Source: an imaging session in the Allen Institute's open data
# A few inhibitory cells in visual cortex grow into a repeated film

A mouse watched the same 81-second film twenty times in a row. Most inhibitory neurons in its primary visual cortex responded about as before, or a little less. A few grew more active, 17 of 524 strongly so. Within about ten minutes they developed large responses to particular moments of the film, some of which they had almost ignored on the first showing. They kept these responses until the repeats ended, then fell back. At that same change of film the mouse grew restless, and a much larger set of cells nearer the surface surged by more than its movements would predict.

At rest, the average of all the inhibitory cells changed by only 2% across the repeats. What changed was which cells were active. This is one session in one mouse, and familiarity is the likeliest reading of it, though not the only one.

## The circuit and the experiment

Cortical inhibition comes from several families of cells. Parvalbumin (PV) cells inhibit the cell bodies of excitatory neurons and closely follow local activity. Somatostatin (SST) cells inhibit dendrites. VIP cells mainly inhibit other inhibitory cells, especially SST cells, which inhibit them in return. Neurogliaform cells, common in layer 1, spread a slow inhibition over the uppermost dendrites. These families, and the subtypes within them, follow the animal's state in different ways (Bugeon et al., 2022, Nature).

In this six-month-old male, the calcium indicator jGCaMP8s was targeted to inhibitory neurons of all families. Eight planes, each 400 µm wide and lying 32 to 331 µm deep, were imaged 9.5 times a second. Judged by depth, they run from layer 1 to about the top of layer 4. Of 597 cell bodies, 524 gave clear signals. Their molecular types were not available, so every family name attached to them below is a guess.

There was no task or reward. For 76 minutes the head-fixed mouse saw natural films: 28 different ones of about a minute each, then one film twenty times, then 27 more different ones. Whether it had seen them on an earlier day is unknown. It was free to run on a disc and did so 16% of the time. Film times here follow the cells' responses to cuts, which came two seconds after the logged times.

Activity is given as the percentage change in a cell's fluorescence from its usual level, meaning its level while the mouse rested and watched the once-shown films. Zero therefore stands for ordinary activity during vision, not for silence.

## Seventeen cells build up a response

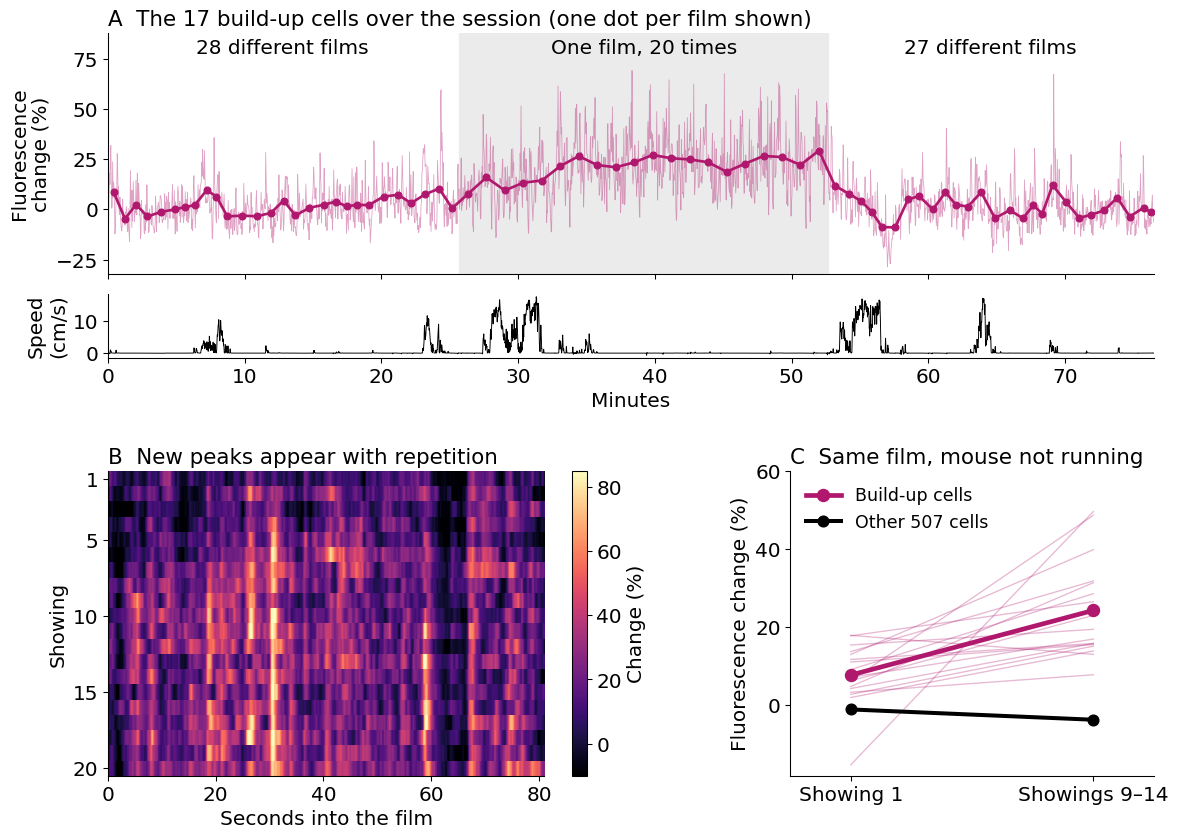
The build-up cells are those that stood more than 15% above their usual level during the last six showings. They make up 3% of the population and are the tail of a continuum: a line at 10% would take in 42 cells.

A cell could pass this test just by liking the film, and a typical once-shown film lifted about 20 cells as high. But such a cell should like the first showing too. These cells did so only slightly. They averaged +8% on the first showing and +24% on showings 9 to 14, which played no part in choosing them. Sixteen of the 17 rose, while the other 507 cells slipped from −1% to −4%. The mouse was not running during any of these showings. The rise levelled off between the fifth and tenth showings; running, on and off through showings 2 to 8, blurs its course. From the sixth on, every showing drove the group harder (at least +19%) than any of the 55 once-shown films (at most +12%).

The growth was broad but uneven. The group gained in 73 of the film's 81 seconds, typically by 16 points. The largest gain came at 30.5 seconds, from +12% on the first showing to +75% on showings 9 to 14, while an existing peak at 11 seconds stayed put (+32%, then +31%). On average a cell gained 32 points in its favourite fifth of the film and 7 in its least favourite. The responses also changed shape, which simple amplification would not do. A typical cell's first showing correlated 0.52 with its late average, against 0.72 for individual late showings.

Several dull explanations fail. The surrounding tissue did not brighten, and neither did neighbouring cells. The focus ended the session within 3 µm of where it began. The rise did not persist as a drift would: during the later films the cells rested slightly dimmer than during the earlier ones. Long runs during other films left no lasting rise. Drowsiness is a more serious rival, since the mouse did not run for the last twelve showings. But the cells that track movement give an indirect gauge of arousal, and in resting periods matched on that gauge the build-up cells stood at +25% during the late repeats and at 0% during the other films.

The eyes remain a possible cause, because no gaze record was available. A shift of gaze could bring new parts of a scene onto a cell's receptive field, and some of the new peaks did come and go between showings. Against this, the most reliably visual of the other cells followed the same time course on the first showing as on late ones. Their correlation with the late average was 0.69, against about 0.70 for individual late showings.

## They were a distinct set beforehand

The build-up cells also stood out when nothing was repeating. Most inhibitory cells here wandered up and down around a high level. The build-up cells sat lower in their range and made occasional large excursions. The skewness of their fluorescence, which measures this lopsidedness, was 1.2 during the once-shown films, against 0.4 for the rest. In the late repeats a typical build-up cell spent 13% of the film in the upper half of its response range, against 32% for the population.

They also shared a weak private signal before the repeats began. Once the main population-wide fluctuations were set aside, their average correlation with one another was 0.10. Random sets of cells from the same half of the field gave 0.01, and none of 2,000 such sets exceeded 0.06. The cells occurred in all eight planes. Thirteen of the 17 lay in one third of the field, which held 36% of all cells, but the pattern was noticed after the fact and may be chance.

SST cells are the natural candidates, although several build-up cells lay in the top two planes, where SST cell bodies should be rare. In layer 4 of visual cortex, SST cells become more active as a grating grows familiar over days, while PV cells become less active (Hayden et al., 2021, Journal of Neuroscience). The present cells suggest that something similar can happen within minutes, for a complex film, after a handful of exposures. One possible mechanism is that excitatory cells which fire together at a given scene strengthen their synapses onto a few SST cells. Those cells would then deliver dendritic inhibition just when that scene returns. Excitatory cells were not imaged, so this is a guess.

## The other cells form three overlapping groups

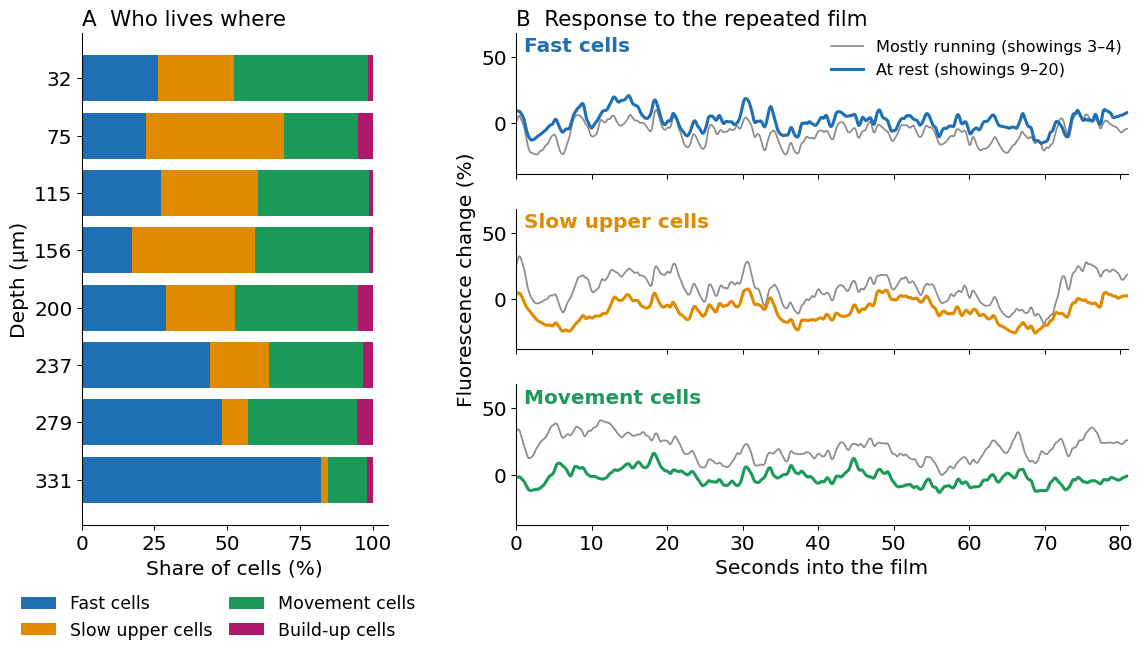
Every one of the 524 cells followed the repeated film more consistently than chance. The median correlation between two showings was 0.39, where chance rarely exceeded 0.04. The code was dense and widely shared: five common time courses accounted for 65% of the repeatable response. Even so, the population's activity on a single showing identified the correct second of the film, out of 81, in 86% of cases.

Their activity during the once-shown films sorts the remaining cells into three groups. The groups grade into one another, but 88% of cells received the same assignment from the early films as from the late ones. The visual responses described next come from the repeated film, which played no part in the sorting.

Fast cells, 187 of them, were the most faithful to the film, with a correlation of 0.49 between showings. Their responses changed on a timescale of 1.4 seconds. They had the largest cell bodies, about 14.4 µm across against 12.8 µm for the other two groups. They made up about a quarter of the cells in the upper planes and 82% of those at 331 µm. Running lowered them by 3–5%. Many of those below layer 1 are probably PV cells, echoing the excitatory activity around them.

Slow upper cells, 135 of them, followed the film in long swells, with a timescale of 2.7 seconds and a correlation of 0.40. They made up 47% of the cells at 75 µm and only one of the 45 cells at 331 µm. Running raised them by 20%. Their slowness could lie in their firing or in how they handle calcium.

Movement cells, 185 of them, were the least faithful to the film (0.29) and the most affected by running, which raised them by 29%. They were common at every depth but the deepest. These last two groups probably contain most of the VIP and neurogliaform cells. VIP cells are known to follow locomotion closely (Millman et al., 2020, eLife).

The effect of running thus faded with depth as the mix of cells changed, from about +16% in the planes down to 200 µm to +1% at 331 µm. Running significantly raised 69–81% of the cells in each upper plane. At 331 µm it raised 24% and lowered 42%, although these small falls depend on how much of the surrounding tissue's glow is subtracted. The fast cells' failure to rise was unexpected, since running during visual stimulation has been reported to raise PV, SST and VIP cells alike (Pakan et al., 2016, eLife). The length of this mouse's runs, discussed below, may explain the difference.

## Upper cells wane with repetition and over the hour

About twice as many cells fell by ten points during the repeats as rose by that much. The mirror image of the test for build-up cells picked out 35 cells, of which 31 lay at 156 µm or shallower and 23 were slow upper cells. They went from −7% on the first showing to −20% on showings 9 to 14. The slow upper group as a whole lost about five points, and the movement cells about six, so waning arousal may contribute. The fast cells barely changed, going from −1% to +1%.

The slow upper cells also dimmed most over the session, a trend that has been removed from the other numbers here. Between the first and last ten minutes, their resting fluorescence fell by 17%, against 9% for movement cells and 4% for fast cells. The contrast held among cells at the same depths, and the gap from the movement cells opened early in the session. They may be habituating to films in general, although unequal bleaching could look the same.

The timing of the responses did not wear away. Among showings 9 to 20, those 15 minutes apart were at least as alike as consecutive ones (correlations of 0.48 and 0.43).

## Upper cells surge as the repeats end and the mouse stirs

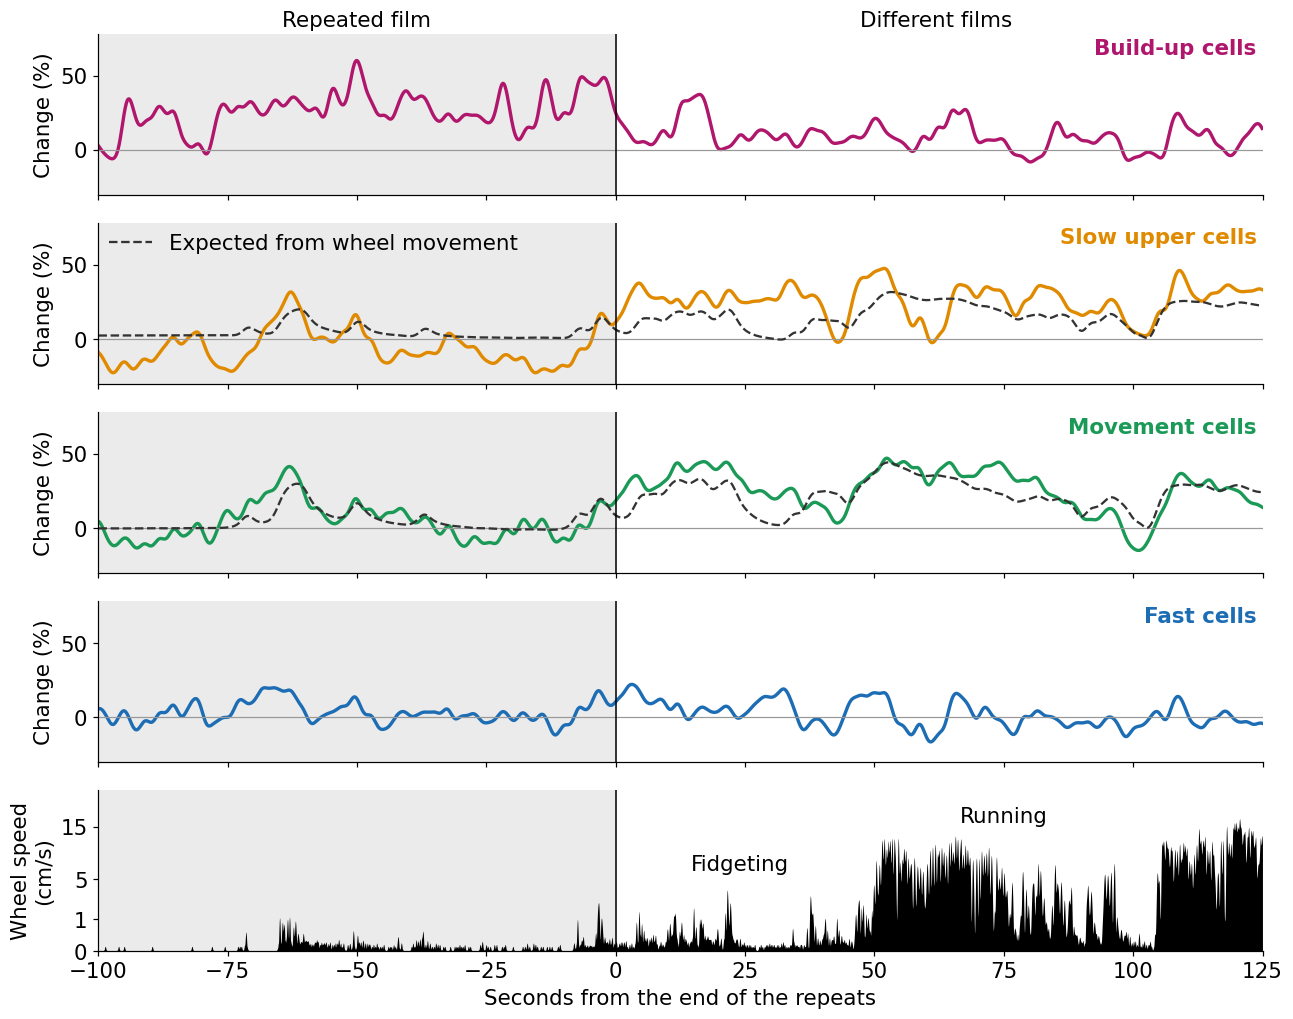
After 27 minutes of one film, a different one began. The slow upper cells went from −9% in the preceding 45 seconds to +25% in the following 45. The movement cells went from +2% to +29%. The build-up cells fell from +29% to +12%, and the fast cells moved only from +2% to +6%.

An ordinary change of film did nothing like this. In 39 other changes with little or no running, the slow upper cells never exceeded +11%, nor the movement cells +14%. The opening of the session's very first film did come close, at +20% and +29%.

But the mouse was far more restless than at an ordinary change. It averaged only 0.24 cm/s and did not run for 50 seconds, yet it fidgeted through about half of that time, against 3% at a typical change. Judging by the rest of the session, such fidgeting alone should have brought the movement cells to about +19% and the slow upper cells to +10%. The movement cells' extra rise was within their range at other times. The slow upper cells' extra 15 points exceeded any seen during the other once-shown films.

The slow upper cells may therefore respond to new scenes after a long repetition, much as VIP cells are known to signal unexpected events (Najafi et al., 2025, iScience). They need not have suppressed the build-up cells, whose favoured scenes had simply gone. But the change happened only once, and the mouse had begun twitching about seven seconds beforehand, with both surging groups already rising. Surprise, the content of that one film and a spontaneous awakening cannot be separated.

## A twitch recruits most inhibitory cells

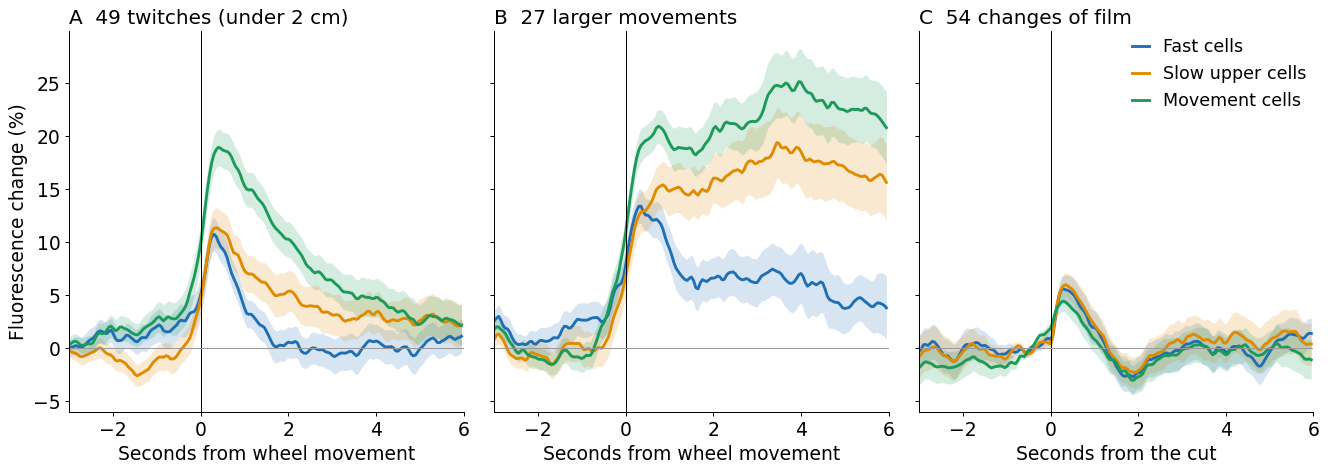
The mouse moved the wheel 76 times after at least eight seconds of quiet. Most of these movements were tiny: 49 covered less than 2 cm in the next ten seconds, typically 6 mm. Yet across the 76, activity rose significantly in 89% of cells and fell in under 1%. The twitches alone raised 82% of cells and produced a population peak of +14%. The average cut from one film to the next produced +5%.

The cells started before the wheel did. The population reached a fifth of its peak about 0.4 seconds beforehand, with an uncertainty range of 0.2 to 0.75 seconds. In the half-second before movement, at least a quarter of cells were already significantly raised. The peak came about 0.3 seconds after the wheel first moved.

This early burst said little about what the mouse would do next. Over the first 0.8 seconds it averaged +12% for twitches and +15% for larger movements. Two to five seconds later the cases had separated, at +3% and +15%. After a twitch, the fast cells had fallen halfway back within a second and the movement cells by about two seconds.

The film did not cause these bursts. For the 31 movements during the repeats, the scenes on screen predicted a rise of under 1%, whereas the cells rose by 13%. Brain motion should brighten some cells and dim others, and changes in blood flow at running onset produce average signals of only about 1% (Yogesh et al., 2025, eLife). The likely source is a broadcast signal that accompanies the start of any movement, from motor areas or from acetylcholine-releasing fibres. Face and eye movements may precede the wheel, so the lead need not mean preparation.

## Long runs fade and leave a trough

The mouse made five long runs, lasting 86 to 268 seconds including pauses. The population signal faded in all five, or in four if only brisk running counts. It averaged +21% in the first 20 seconds of running and +7% in the last 20, although average speed did not fall (4.6 and 6.1 cm/s). The movement cells dropped from +38% to +17%. The fast cells went from +3% to −7%, so their apparent suppression by running arose late in the run.

In the half-minute after a run, the population sat 8% below its usual level. One run ended during the repeats, which allowed the same scenes to be compared. The fast cells were then 14 points lower, and the slow upper cells 15 points lower, than for those scenes during prolonged rest.

Arousal may peak as a run begins and then subside, or hard-working cells may build up a slow adaptation that outlasts the run. But this is the least secure of the findings as a statement about firing. The fade affected 95% of cells and was of similar size at every depth, which is also what widened blood vessels or a change in cellular acidity might do to the indicator. In either case, the measured effect of running on an inhibitory cell depended on how long the animal had been running, and for the fast cells even its sign did.

## What remains open

As the film repeated, activity in this mouse shifted away from a broad set of upper cells that follow arousal and toward a small set that favours particular scenes. Whether that small set holds a memory is untested, because the repeated film never returned after the other films resumed. If it does, these same cells should respond strongly on the film's first showing another day. If they are SST cells, molecular labelling of this tissue should show it.

